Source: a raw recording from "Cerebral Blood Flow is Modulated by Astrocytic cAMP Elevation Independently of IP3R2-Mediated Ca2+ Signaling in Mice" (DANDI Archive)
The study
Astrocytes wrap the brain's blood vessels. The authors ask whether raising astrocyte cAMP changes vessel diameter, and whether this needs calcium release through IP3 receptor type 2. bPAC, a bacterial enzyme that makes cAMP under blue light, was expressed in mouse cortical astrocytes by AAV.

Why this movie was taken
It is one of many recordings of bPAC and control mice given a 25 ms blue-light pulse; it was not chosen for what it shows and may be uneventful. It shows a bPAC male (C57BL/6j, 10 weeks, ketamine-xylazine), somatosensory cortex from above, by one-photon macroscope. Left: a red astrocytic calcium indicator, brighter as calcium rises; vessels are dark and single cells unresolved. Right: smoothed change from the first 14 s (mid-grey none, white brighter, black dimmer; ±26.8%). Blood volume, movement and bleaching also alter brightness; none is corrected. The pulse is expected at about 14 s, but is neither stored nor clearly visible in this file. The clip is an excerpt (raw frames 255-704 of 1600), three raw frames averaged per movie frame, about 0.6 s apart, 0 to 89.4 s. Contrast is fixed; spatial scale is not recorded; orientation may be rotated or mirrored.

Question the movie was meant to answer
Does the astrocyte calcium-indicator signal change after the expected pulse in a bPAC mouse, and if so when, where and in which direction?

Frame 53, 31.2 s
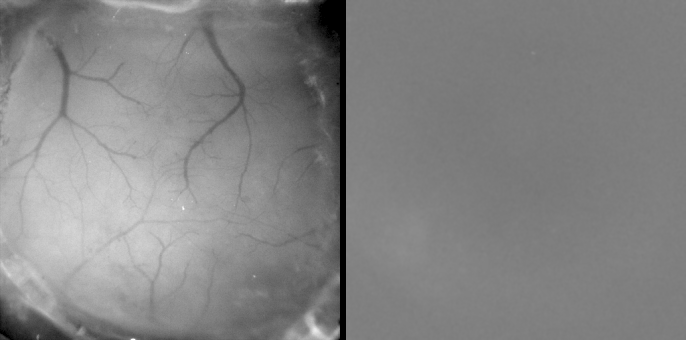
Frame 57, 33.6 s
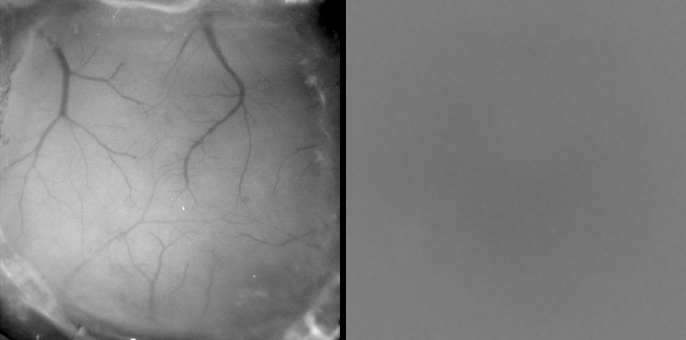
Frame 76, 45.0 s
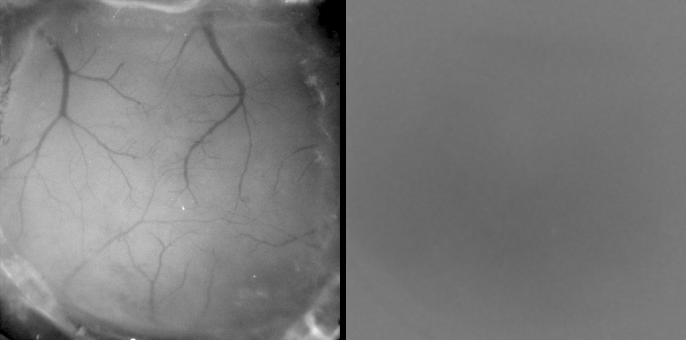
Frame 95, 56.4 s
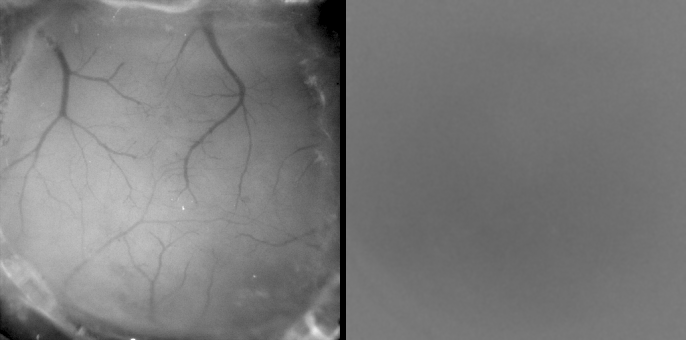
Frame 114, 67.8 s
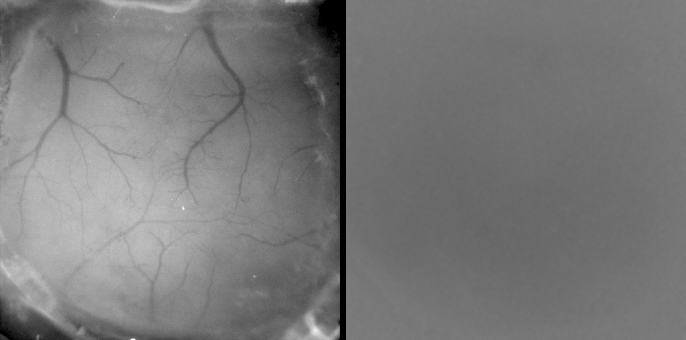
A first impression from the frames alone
Long-lasting dip below baseline that resembles a mirror image of the earlier rise and barely recovers. Frames: the map falls below baseline from about 31 s, reaches a little over 5% in the core near 40-50 s, and is still about 4.5-5% down at 89.4 s. The dip lasts several times longer than the rise and is deepest where the rise was strongest. It levels off and eases slightly, which steady bleaching alone would not do. Controls in the notes drift only about 2-3%, and other bPAC recordings also dip. Inference: calcium may be held below rest (depleted stores, net export, lasting cAMP action), or diffuse arteriolar and capillary blood volume may be raised. A third possibility the notes do not consider is that astrocytes acidify after cAMP-driven glycolysis; several red GECO-type indicators are known to dim at lower pH. If blood volume is the cause, this may be the vascular response the study sought, hidden in the calcium channel.

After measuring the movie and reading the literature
Astrocyte glow undershoots after a cAMP-triggered rise
After a light-triggered burst of astrocyte calcium signal, the same patch of mouse cortex dims a few per cent below its starting level, more than in two control mice at the same time in all four recordings examined, but how fully it recovers and whether calcium, blood or pH causes it cannot be told.

What cannot be tested comes first. There is no reflectance channel, calcium-insensitive protein or pH sensor, so calcium, blood and pH cannot be separated. Two tests also went partly against the finding: in 0021 the rise-dip relation vanishes once baseline brightness is removed (partial rho -0.13, -0.35 to 0.09), and in 0016 the dip is not separable from bleaching when its own pre-pulse slope is used.

Astrocytes here carry a light-driven cAMP enzyme. After the expected pulse their red signal rises for several seconds and then falls through baseline. In the core it reaches -5.5% at 42 s, without clipping or lateral motion. In this movie it is deepest where the rise was strongest, even after baseline brightness is removed (-0.97). All four bPAC recordings, from at least two mice, lie below both controls at 40-50 s: -1.9 to -9.0% against -1.1 and -1.2%.

Whether it barely recovers depends on the bleaching correction. Subtracting the mean control leaves -0.9% at the end, 69% recovery. Extrapolating the movie's own early slope leaves -2.4%, 28% recovery, but the same method misjudges one control by up to 1.9%. Some recovery is secure: this movie regains 0.4% between 45 and 85 s while controls lose 1.3-2.0%, and tiles that rose most recover most in 4 of 4 bPAC recordings.

What dims is inferred. Blood absorbs strongly at 560 nm (established), such darkening is a recognised confound, and the record's title links astrocyte cAMP to blood flow. Against a large vessel response, resolved pial vessels do not widen, where an injected 3% would have shown, and their contrast falls slightly. Control bleaching can also lower contrast, 0016 shows unequal ratios, and capillaries and penetrating arterioles are unseen. An indicator change, calcium below rest or acidification, is slightly favoured. Proportionality is partly built in, as both maps scale with indicator share.

Averaging and smoothing cannot make this dip, which is in the unsmoothed panel; the excerpt hides earlier bleaching and later recovery. The paper was not retrieved and may plot it. The nearest opened work, PMC10487464, uses Gq rather than cAMP. The practical message: late levels need matched bleaching controls, and the excess dip needs a reflectance or inert red channel before it is read as calcium or blood.

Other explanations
1. Bleaching alone: unlikely for the 33-60 s dip of this movie (about 5-10%); a large part of the late level, share uncertain; cannot be excluded for 0016 alone.
2. Capillary or penetrating-arteriole blood volume absorbing 560 nm light: about 40%. FOR: recognised confound, record's title links astrocyte cAMP to blood flow, plausible size (established knowledge). AGAINST: no pial widening, no gain in vessel contrast. Needed tests not possible here: reflectance, two-photon vessels.
3. Calcium below rest: about 30%, part of the 45%. Needs a calcium-insensitive red protein; not available.
4. Acidification dimming the indicator: about 10-15%. Red GECIs differ in pH sensitivity, the indicator is unnamed; one slice study saw no astrocyte pH change with noradrenaline. Needs a pH sensor.
5. Blue-light photoswitching: mApple types brighten transiently; no step in 2 controls described as pulsed. <5%.
6. Extra bleaching of the bright calcium-bound state: estimated small (inference), and strongest-rise tiles recover most in 4/4; may add to the residual in 0021.
7. Motion/focus: lateral at most 0.04 px; axial focus untested.
8. Processing: three-frame averaging, resizing and right-panel smoothing cannot create a 60 s dip seen in the unsmoothed left panel; the excerpt begins at raw frame 255 and stops at 704, so earlier bleaching and later recovery are unseen, and the baseline window itself drifts.

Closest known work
Nearest opened: PMC10487464, optogenetic Gq activation of cortical astrocytes; calcium rises without an astrocyte-specific diameter change. Same: astrocyte-specific blue-light optogenetics in cortex. Differs: Gq not cAMP; the word search found no undershoot, below-baseline or bPAC hit. Left as new: only the bPAC-associated post-rise dimming and its spatial relation to the rise, and only against what could be opened.
PMC11177117 (passages): widefield jRGECO1a at 560 nm; haemoglobin darkens the green fluorophore and is corrected; haemodynamic response has a post-stimulus undershoot. Not astrocyte cAMP.
PMC12119086 (passages): haemodynamic occlusion in neuronal GFP, comparable to activity-sensor signals.
PMC6981284 (passages): in vivo astrocyte Ca2+ and cAMP with noradrenaline; no undershoot in the passages read.
PMC4846379 (passages): red GECI photoswitching. PMC13167472 (passages): pH sensitivity. PMC13355343 (passages): Ca2+/cAMP crosstalk in slices. PMC12462443 (passages): astrocyte calcium with fMRI; no undershoot in the passages read. PMC12554215: abstract only, red-light adenylyl cyclase in astrocytes.

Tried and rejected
Own-slope bleaching correction: rejected as the sole correction because it fails on a control by up to 1.9%, but reported since it goes against strong recovery. Earlier wording 'three subject ids': withdrawn; the record supports at least two. Proportionality in all recordings: narrowed to 3 of 4 after 0021 failed the partial test. Vessel width: validated by injection, speaks only for resolved pial vessels of unknown type; some fine-vessel values at 20-24 s are corrupted by saturation. Vessel/flank ratio: not decisive. Fine-scale texture: inverted in 0023 and 0021, near zero at 6 px in 0016 and 0028. Simple rho as mechanism: rejected, baseline predicts the dip too (-0.84). Lower starting brightness in 0023 than 0021 (6445 vs 10322 raw): not interpreted; order, light power and offset unknown. Raw frames after 704 unavailable.

